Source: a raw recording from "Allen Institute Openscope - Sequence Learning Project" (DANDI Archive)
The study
Head-fixed mice on a running wheel passively watch three 2 s greyscale natural movie clips (A, B, C) while two-photon microscopy images visual cortical areas, before, during and after training on the fixed order A-B-C. The collection was made to ask whether cortical neurons come to predict a learned sequence, and whether this is common to several areas.

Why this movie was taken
One recording of many, not chosen for its content. Awake male mouse 680787 (101 days, Cux2-CreERT2;Camk2a-tTA;Ai93), anteromedial visual cortex (AM), 169 µm deep, 57 min into a training session, in the random-order part after 500 A-B-C repeats; one earlier training session. GCaMP6f in upper-layer excitatory neurons brightens when a cell fires. Left: fluorescence, fixed contrast. Right: dF/F against each pixel's clip median, 0% black to +57% white; decreases are not shown. Flickering speckle is noise. 142 frames, 0-59.26 s, about 0.42 s apart, 4 raw frames averaged each; 1.19 µm per pixel; motion-corrected, smoothed. Onsets (s): C -1.2; A 0.8, 2.8; C 4.8, 6.8, 8.8; A 10.8; grey 12.8; B 14.8; C 16.8; grey 18.8, 20.8; A 22.8, 24.8; C 26.8; B 28.8; C 30.8; B 32.8; grey 34.8; A 36.8; C 38.8; A 40.8; grey 42.8; B 44.8; C 46.8; B 48.9, 50.9; C 52.9; A 54.9; B 56.9; C 58.9. Running: mainly 21-30 s (3 s mean up to 7 cm/s), otherwise about 0-1.

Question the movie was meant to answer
Which cells, if any, change brightness, when, and is there any relation to clip identity, grey screen or running?

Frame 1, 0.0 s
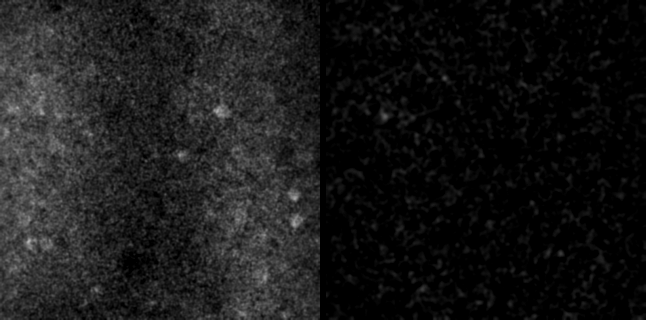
These are excitatory pyramidal neurons of upper layer 2/3 in AM, a higher visual area that receives input from primary visual cortex and, as known from other work, carries signals about motion and locomotion. When such a neuron fires, voltage-gated channels admit calcium, GCaMP6f binds it and brightens within roughly a hundred milliseconds, then fades over several hundred as calcium is pumped out and buffered. Each spike burst therefore appears as a brief flash filling the soma, while single spikes may be lost in the noise. The experiment asks whether these cells follow clip identity, grey screen or running, and whether 500 A-B-C repeats have left any trace of expectation once the order is randomised.

Now, about 1.2 s into clip C with the mouse nearly still, the population is quiet. A handful of somata stand out from diffuse neuropil, but resting brightness also depends on indicator level and does not by itself mean firing. Only one soma-sized patch, to the left of the dim band, rises modestly above its median, with a fainter, smaller spot nearby; one frame cannot separate a weak or decaying transient from noise. The dim band is probably the shadow of an overlying blood vessel, so activity beneath it would be harder to detect.

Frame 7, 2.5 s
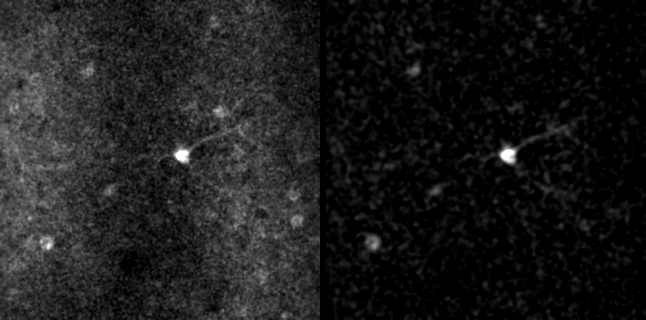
Clip A, which began at 0.8 s, is accompanied by sparse, staggered firing rather than a shared onset response. The field stays quiet until 1.7 s, when a soma just right of the dim band lights up as a ring, its nucleus dark because GCaMP6f is largely excluded from it. The cell stays bright at 2.1 s and is near baseline by 2.5 s, as expected of a brief burst.

A second neuron, at the edge of the band, starts to rise at 2.1 s and by 2.5 s saturates the dF/F scale, so it has probably fired a strong burst. A process running up and right from its soma brightens too, probably a dendrite taking in calcium as spikes back-propagate. Three weaker somata left of it join at 2.5 s.

The mouse is nearly still, so running is an unlikely cause. The different delays could reflect tuning to different moments of the clip, but spontaneous firing remains possible; the A starting at 2.8 s offers a test. The faint patch at 0.0 s did not persist.

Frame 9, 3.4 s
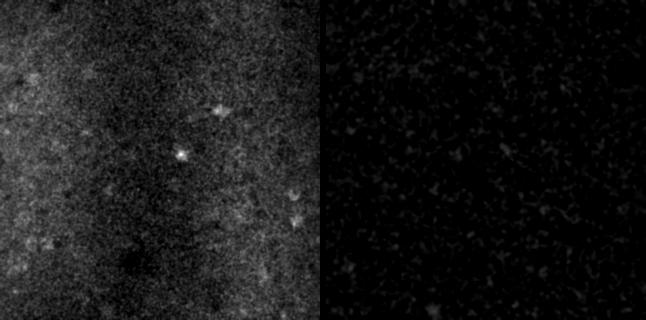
The burst seen late in the first A is ending, and its neurons are returning toward rest as calcium is pumped out and buffered. The strongly active neuron at the edge of the dim band falls from saturation to a modest dF/F by 2.9 s and shows none at 3.4 s, so its firing probably stopped or slowed sharply soon after 2.5 s. Its calcium is not yet cleared, however: raw fluorescence in the soma is still nearly twice its level before the burst at 3.4 s, a lag that dF/F hides because this cell's median is high. The bright dendrite has already gone at 2.9 s, as expected where a thin process has more membrane to pump calcium through for its volume.

Two of the three weaker cells also fade by 2.9 s, while the middle one stays lit until then and is gone by 3.4 s. Resting somata nearby keep their brightness and outline, so a focal shift is unlikely to explain these drops.

The repeated A, only 0.6 s old, has evoked no clear response. The first A's activity began about 0.9 s in, so the test is still open.

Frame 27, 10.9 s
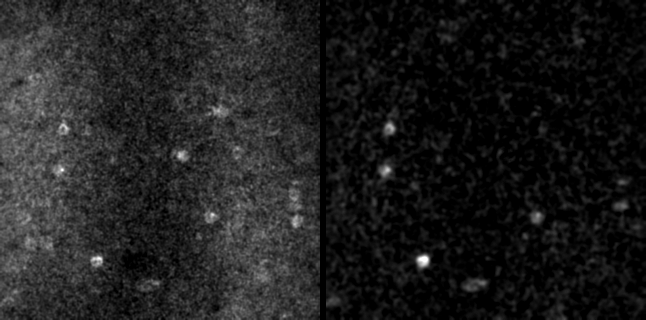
A star-shaped neuron just right of the band, silent until now, fires one strong burst as the repeated A gives way to C. It is at rest at 4.6 s, bright with its whole crown of dendrites lit at 5.0 s, 0.2 s after C's onset, and almost dark by 5.5 s, probably a few closely spaced spikes back-propagating through the arbor. C's onset could have driven it, but it does not answer the Cs at 6.8 and 8.8 s.

The repeated A itself leaves the field nearly silent. Only the uppermost of the three weak cells from the first A rises faintly, at 4.6 s, 1.8 s into the clip against 1.7 s before, which hints at timing within A.

The band-edge neuron fires two bursts in the second C. Its raw fluorescence lifts at 6.7 s, about when that C begins; soma and dendrites are lit at 7.1 s, dim at 7.6 s and relit at 8.0 s, before a slow decline. The three Cs therefore recruit different cells. Lower-left cells are active from 9.2 s, before A begins at 10.8 s, so A did not start them.

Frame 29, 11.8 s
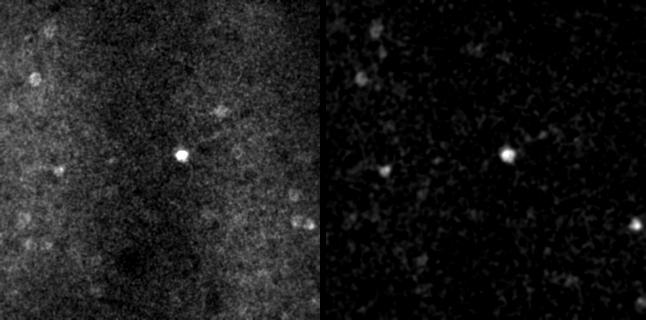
AM's activity passes from one small group of neurons to another during the first second of clip A, rather than the whole population rising together. The neuron at the band's edge, dim at 10.9 s, bursts again: by 11.3 s its soma is near saturation and its up-and-right dendrite is lit, again consistent with back-propagating spikes. By 11.8 s the dendrite is fading while the soma stays bright. This burst comes within 0.5 s of A's onset, against more than 1 s in the first A and none in the second. With its bursts during C, this argues against a fixed, clip-locked response, though partial visual drive remains possible.

The lower-left neuron clears its calcium from saturation to near baseline in 0.9 s, so its firing has probably stopped. One left-side neuron peaks at 11.3 s, then declines. By 11.8 s a right-margin neuron is bright and two upper-left cells are weakly active. The margin cell is bright enough to suggest real firing, but movement there remains a caution. The wheel averages 1 cm/s over 9-12 s, so a brief movement or a rise in arousal could have contributed to this turnover.

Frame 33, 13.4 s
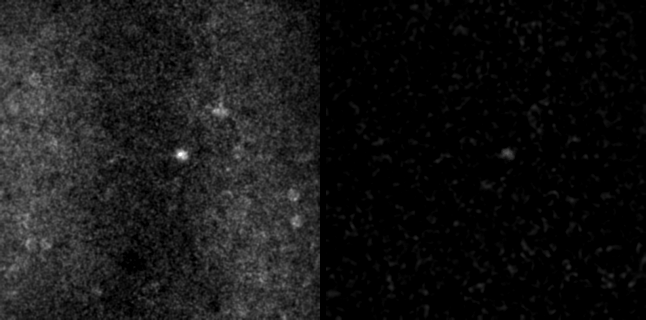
AM's upper-layer population falls nearly silent as clip A gives way to grey at 12.8 s, but the decline starts before the screen changes. The neuron at the band's edge reaches saturation at 12.2 s even though its dendrite has faded, so it probably fired more spikes. Its soma is already dimmer at 12.6 s and only faint by 13.4 s, a decay consistent with calcium clearance after firing slows. The right-margin neuron also drops sharply by 12.6 s. Loss of the clip therefore cannot have started these declines, though it may help keep the cells quiet.

Late in A a lower-left soma flashes at 12.2 s, and a small cell inside the band appears weakly at 12.6 s. With it comes the upper-left cell that lit at 2.5 s and faintly at 4.6 s. It has now risen 1.7-1.8 s into all three As and at no other time, so it may be tuned to a late passage of this clip, although each rise was weak and brief. In V1, neurons answer natural movies with sparse episodes fixed in time but variable in gain [PMC8397750].

No soma shows a convincing new response in the first 0.6 s of grey, which is too short to exclude a delayed one.

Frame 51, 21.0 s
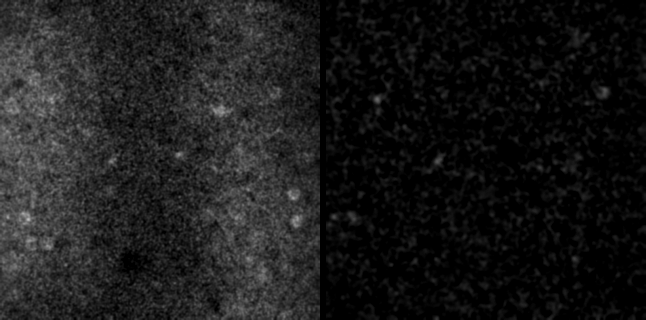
AM stays silent through the rest of the grey, then recruits a short chain of different cells from mid-B into the start of C. An upper-right cell is active at 15.6-16.0 s, 0.8-1.2 s into B; a cell just left of the band-edge neuron flashes at 16.4 s; and a top-left corner neuron is bright at 16.8 s, just as B ends. By 17.2 s, 0.4 s into C, one lower-left neuron saturates, an upper-left cell is bright beside a weaker neighbour, a second cell fires at the top margin and the top-left neuron is still lit. The chain began in B, so C's onset cannot have started it, though C may have recruited the last members. Almost all have cleared their calcium by 18.5 s, while C still plays, so grey did not end the firing.

Grey at 19.8 s is silent. At 21.0 s, as running begins, several somata are faintly active, too weak to assign to locomotion.

The band-edge neuron keeps losing raw fluorescence until about 18 s while nearby somata hold steady. Its glow through this grey and B was therefore probably lingering calcium or weak continued firing rather than resting indicator.

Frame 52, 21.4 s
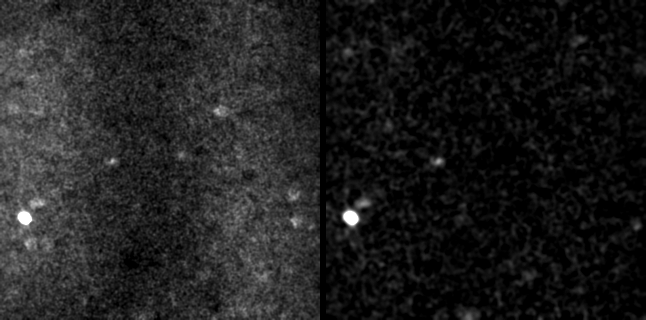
A single lower-left pyramidal neuron fires a strong burst in the middle of grey, about 2.6 s after the last clip ended. Its soma was a dim ring at 21.0 s with little dF/F and saturates both displays 0.4 s later, so many spikes probably arrived close together. No clip can have triggered it directly. The burst coincides with the start of running, and in other work locomotion and arousal raise the excitability of visual cortical cells, partly through neuromodulators. One coincidence in one neuron cannot separate that from spontaneous firing.

The population does not rise with it. A neighbour just above it and a small cell inside the dim band are weakly active, while the faint upper cells seen at 21.0 s fade. Several other somata blur or change shape, as expected if running shifts the focal plane, so these weak changes are doubtful; the saturated burst is too large and local for that explanation.

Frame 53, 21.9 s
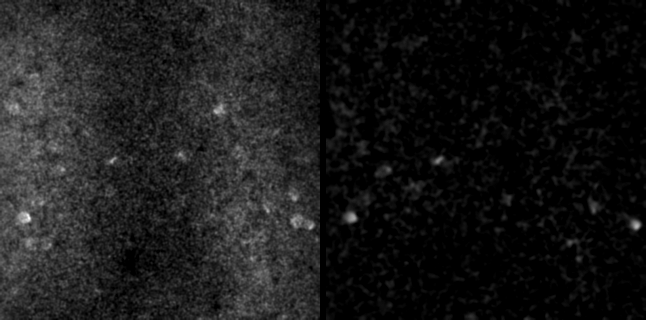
Calcium in the lower-left neuron drops steeply within one sampled step, still in grey and during the window in which running starts. Its soma falls from saturation to a moderate dF/F, as expected if spiking slowed and calcium is being cleared. The whole field matches its usual appearance less well at this moment, however, so a shift of the focal plane probably exaggerates the drop, and it is not yet clear that the burst is over. The weakly active neighbour above it fades too.

A small soma at the right margin, only faint at 21.4 s, now rises clearly, while the larger ring-shaped soma touching it shows almost no dF/F. The small cell may therefore be firing, but the same tissue movement makes the rise uncertain. The small cell inside the dim band stays weakly active, and another left-side soma appears faintly. So far the run is accompanied by scattered, brief activity rather than a population-wide increase. Running speed is known only as 3 s averages, so no single cell can be timed against its onset.

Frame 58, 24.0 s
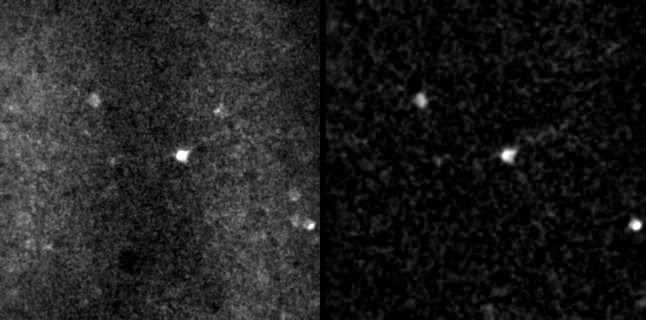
AM's firing passes to a new set of neurons soon after clip A begins at 22.8 s. The lower-left neuron brightens strongly again at 22.3 s, still in grey, before fading by 23.1 s, so it probably fired a second burst. Part of the dip between its two peaks is likely movement, because the small right-margin cell vanishes at 22.3 s, when the tissue is furthest from its usual focal plane. That margin cell, back weakly at 22.7 s, saturates by 23.1 s with focus recovered and stays bright, so it is probably firing strongly.

The band-edge neuron, quiet at 23.1 s, is bright at 23.5 s and saturated at 24.0 s, its up-and-right dendrite faintly lit. An upper-left cell beside the band joins last. The band-edge neuron has now fired in three of four As, missing only the one that immediately repeated another. Partial drive by A, with adaptation on repeats, is therefore plausible, though its bursts during C and the current running leave other causes open. The A at 24.8 s, also a repeat, is a useful test.

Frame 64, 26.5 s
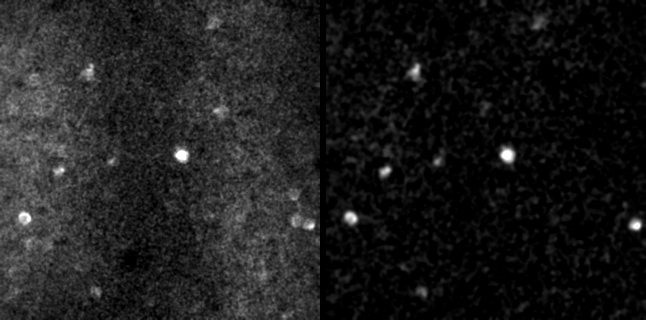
AM's second A in a row, begun at 24.8 s, recruits strong firing within about 0.4 s, so repetition alone does not silence these cells. The band-edge neuron's calcium is decaying at 24.8 s, then saturates at 25.2 s with dendrites lit to the upper and lower right, as expected of a fresh burst with back-propagating spikes. The dendrites clear by 26.1 s, while the soma stays bright. This neuron has now fired in four of five As, which strengthens partial drive by A and weakens simple repeat adaptation. Running could instead have raised its gain, since the silent repeat came at rest.

A left-side neuron saturates alongside it, as it also peaked 0.5 s into the A at 10.8 s, and fades by 26.5 s. The lower-left neuron that burst in grey builds again from 25.6 s into a bright ring, so it is not specific to grey. At 26.5 s, 1.7 s into A, the upper-left cell of earlier As gives its largest rise yet; it stayed dark late in the A before, so four of five As have evoked it. The right-margin cell remains bright throughout. About six cells are active at once, no more than at 10.9 s, when the wheel barely turned.

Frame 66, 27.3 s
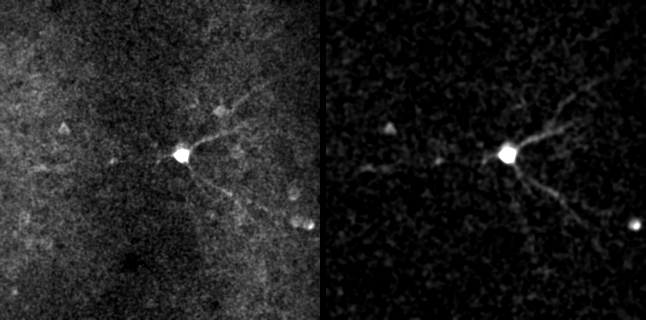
The band-edge neuron fires what looks like its strongest burst yet about 0.5 s into clip C. Its soma, still bright from A at 26.9 s, saturates more widely at 27.3 s, and thin processes light up on several sides at once: two branches up and right, one down and right, and a faint, long one running left across the dim band. Back-propagating spikes probably admitted calcium throughout the right-hand branches, likely basal or oblique dendrites since they lie in the imaging plane; the leftward process is not yet securely joined to this soma. The neuron also burst early in an earlier C, so A is not its only effective stimulus. Clip onsets, running or intrinsic bursting remain possible causes.

The others do not follow it. The lower-left ring is nearly gone by 26.9 s, with neighbouring somata unchanged in outline, so its firing has probably stopped. The upper-left cell fades by 27.3 s. A left-side soma appears at 26.9 s and stays moderately active, while the right-margin cell remains bright from A into C, suggesting that its firing is not tied to one clip.

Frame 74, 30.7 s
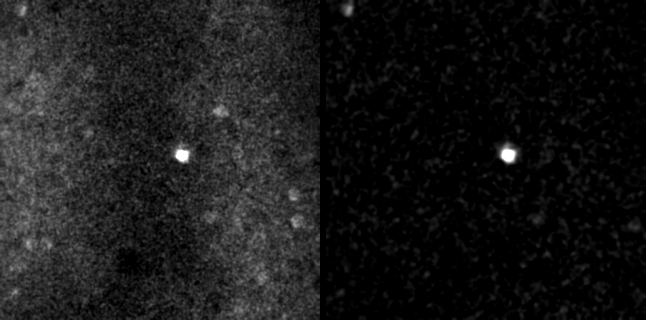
The band-edge neuron fires at least two more bursts across the C-to-B change, then begins to quiet. Its soma saturates throughout, hiding individual bursts, but its faster-clearing dendrites show them: dark at 27.7 s, relit at 28.6 s before B begins at 28.8 s, partly faded at 29.0 s, and relit at 29.4 s, 0.6 s into B. They are dark again by 29.8 s, and the soma's glow shrinks by 30.7 s as calcium probably clears. Repeated bursting through A, C and B argues against selectivity for one clip and suits sustained excitability, perhaps raised by running, which is now ending. The long leftward process across the dim band lights with the dendrites in both bursts, so it probably belongs to this neuron.

The right-margin cell fades from 28.6 s and is nearly gone by 29.4 s. A small cell beside the band-edge soma and a lower-left corner cell flash briefly. The top-left corner neuron that fired as the first B ended appears again at 30.7 s, 1.9 s into this B. Both Bs so far have ended with it, so it may respond to B's final frames, although two trials could be chance.

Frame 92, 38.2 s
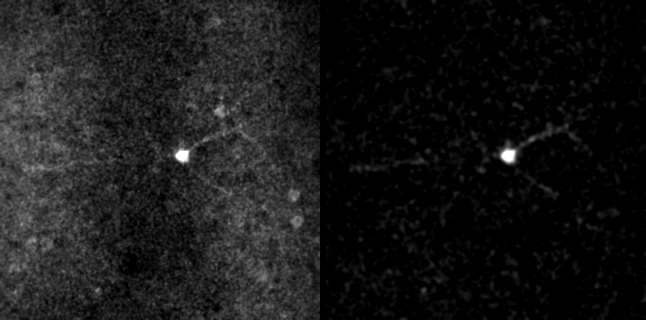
AM narrows to essentially one strongly active neuron, the band-edge cell, which quiets as running ends and then bursts again with the mouse nearly still. Its soma falls from saturation to moderate dF/F by 31.9 s in C and is faint at 33.2 s, as expected of calcium clearance after firing slows. It rises again at 34.5 s, while B is still playing, and by 34.9 s is saturated with its dendrites and leftward process lit, only 0.1 s after grey began. The burst therefore starts late in B; B's final frames, B's offset or intrinsic bursting could all explain it, and it does not show that a clip is unnecessary. The dendrites are dark by 35.3 s. Running, by contrast, is dispensable for strong firing.

The soma has dimmed by 37.4 s and saturates with lit dendrites at 38.2 s, 1.4 s into A, its fifth A of six. Repeated co-activation strengthens the leftward process's link to this cell; its length suggests an axon or a tangential dendrite.

The top-left corner neuron peaks at 31.1 s, just after the second B, and fires again at 34.9 s as the third ends: three Bs of three. A brief left-margin flash at 37.0 s could be movement.

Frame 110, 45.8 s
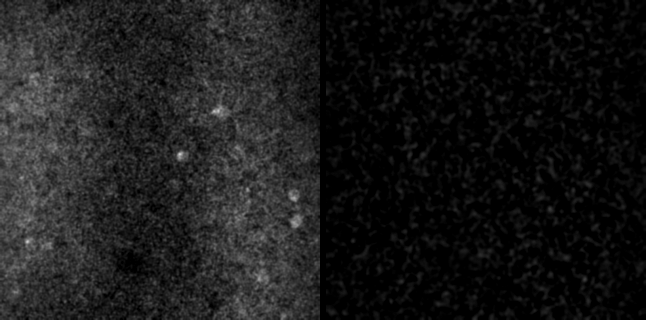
The band-edge neuron fires one more well-defined burst during clip A, while most of AM's imaged population stays silent with the mouse nearly still. Its calcium from the previous A is clearing by 39.5 s, 0.7 s into C, and is still draining, with no dF/F, as the next A begins at 40.8 s. At 42.0 s, 1.2 s into A, the soma is bright again and the up-and-right dendrite relit, probably by back-propagating spikes; both are still lit at 42.4 s, when the soma saturates, so firing lasted several hundred milliseconds. This makes six of seven As with firing, here without running, the best support yet for partial drive by A. Its bursts in C and B, and its high overall rate, still allow coincidence.

The dendrite is dark by 42.9 s and the soma dims steadily through grey, as expected of clearance after firing stops. Raw fluorescence is still falling at 45.8 s, 1.0 s into B, with no new rise, so this B has evoked no visible response so far.

The upper-left cell that rose late in earlier As stays dark late in both of these, so its response is unreliable at best. A soma near the lower margin flashes once at 43.7 s, in grey.

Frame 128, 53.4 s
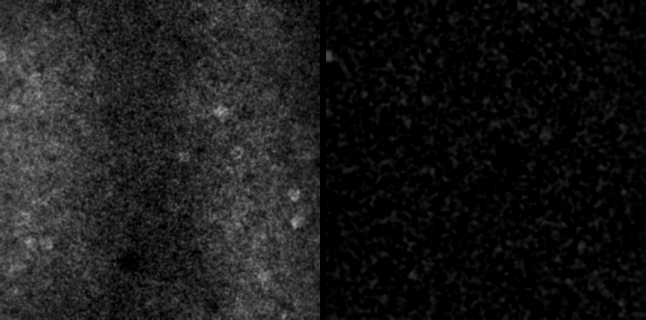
AM's imaged population is almost silent through two Cs and two consecutive Bs, with the mouse nearly still. The main exception is the top-left corner neuron, which is bright at 47.1 s, 0.3 s into C and just after B ended, and almost dark by 47.5 s, so it probably fired one short burst. It has now fired within about 0.3 s of the end of four Bs in a row, three followed by C and one by grey, and has shown no comparable burst otherwise. The final frames of B, or their removal, are therefore a better candidate cause than C. The two Bs from 48.9 s then end without it, so the response fails on some trials. The C at 53.4 s, 0.5 s old, finds it dark, while a different soma cut by the left margin brightens weakly and could partly reflect movement.

The band-edge neuron shows no rise in either B or C. Its raw fluorescence keeps falling until about 48.3 s, probably as the last calcium clears, which dF/F hides because frequent firing raises its median. Its quiet since grey, with no A shown, fits partial drive by A; the A at 54.9 s is a useful test.

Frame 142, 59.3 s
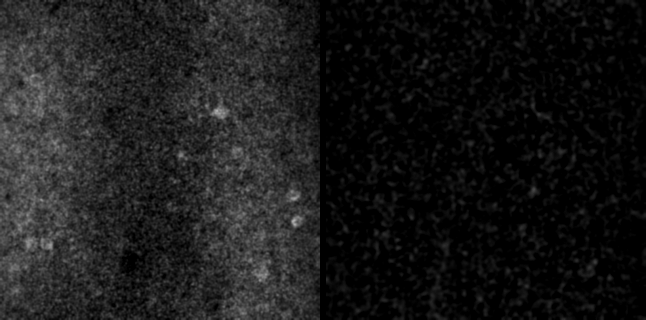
AM stays almost silent through another C, A and B, and the band-edge neuron does not answer the test A that began at 54.9 s. Its soma shows no dF/F rise at any sampled time in the clip, and raw fluorescence stays near its resting level. A weak response could hide beneath its raised median, but a burst like the earlier ones should show. It has therefore fired in six of eight As, and this failure was not an immediate repeat. That weakens partial drive by A and favours firing in active epochs, set by intrinsic or network state. The upper-left cell is silent late in this A too.

A few other cells fire singly: a right-side soma at 53.8 s, 0.9 s into C, and weakly the lower-left corner cell at 55.1 s. A lower-right neuron rises at 57.6 s, peaks strongly as a ring at 58.0 s, 1.1 s into B, is nearly dark at 58.4 s and brightens again at 58.8 s, consistent with two short bursts.

Over the minute, firing was sparse, with no shared clip or grey response. Up to about ten cells were active in a few seconds both during the running bout and at or near rest, which leaves any locomotion effect, like sequence prediction, unestablished.

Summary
Upper-layer excitatory neurons in AM fire in sparse, brief bursts, each filling the soma with calcium that GCaMP6f reports until it is cleared. Small groups took turns rather than the population rising together. The most active cell, at the edge of the dim band, burst in A (2.5 s), C (7.1 and 8.0 s) and A again (11.3-12.2 s); a star-shaped neuron fired once at 5.0 s, just after C began, and several scattered cells joined around 9-12 s. Another group fired from mid-B into C (15.6-17.2 s). As running began, a lower-left neuron fired in grey (21.4 and 22.3 s); the right-margin cell stayed bright from 23.1 to 29.0 s, and the band-edge cell burst repeatedly through A, C and B (23.5-29.4 s). At near rest it burst from late B into grey (34.5-34.9 s) and in A (38.2, 42.0-42.4 s), then fell silent. Only isolated flashes followed, among them a top-left cell (47.1 s), a right-side cell (53.8 s) and a lower-right cell (58.0 s).

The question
The movie answers partly. Nearly thirty scattered somata change, dominated by the band-edge neuron. There is no shared response to clip onset or grey. That neuron fired in six of eight As, but with variable delay and also in C and B; it failed in the As at 2.8 and 54.9 s. Two quieter cells relate better to clip timing, though both were picked out after the fact. An upper-left cell rose 1.7-1.8 s into four of the first five As (2.5, faintly 4.6, 12.6 and 26.5 s), then in none of three. The top-left cell fired as B ended in the first four Bs (16.8, 30.7, 34.9, 47.1 s), followed by C or grey, then not in the next two. Firing in grey (21.4 s) shows that a clip need not be on screen. During running (21-30 s) the number of active cells was similar to that at 9-12 and 15-18 s, at or near rest, so a running effect is not established. Sequence prediction cannot be judged from this random-order minute alone.

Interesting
First, the two clip-timed cells resemble the sparse, time-fixed but gain-variable episodes that V1 neurons show to natural movies [PMC8397750]. In a recording of this mouse two days later, a cell at the matching position again rose 1.7-1.9 s into four of six As; one day later it did not. Confidence is moderate for the A cell, low for the B cell, whose position that later recording does not include. Averaging all trials would test both.

Second, the band-edge neuron bursts in active epochs separated by silence. A cell at the same position did so in both later recordings, with the mouse still, so running is not required; the cause is a guess, and whole-session pupil and population data could test it. Its dendrites and a long leftward process clear faster than the soma and relight while it is saturated (28.6, 29.4 s), so they probably resolve separate bursts.

Third, the right-margin cell was active through much of the run and faded as it ended, and focus was steady meanwhile. In other work locomotion selectively enhances speed coding in AM and PM [PMC12796763]. Confidence is low, since it also fired at 11.8 s; many bouts would be needed.

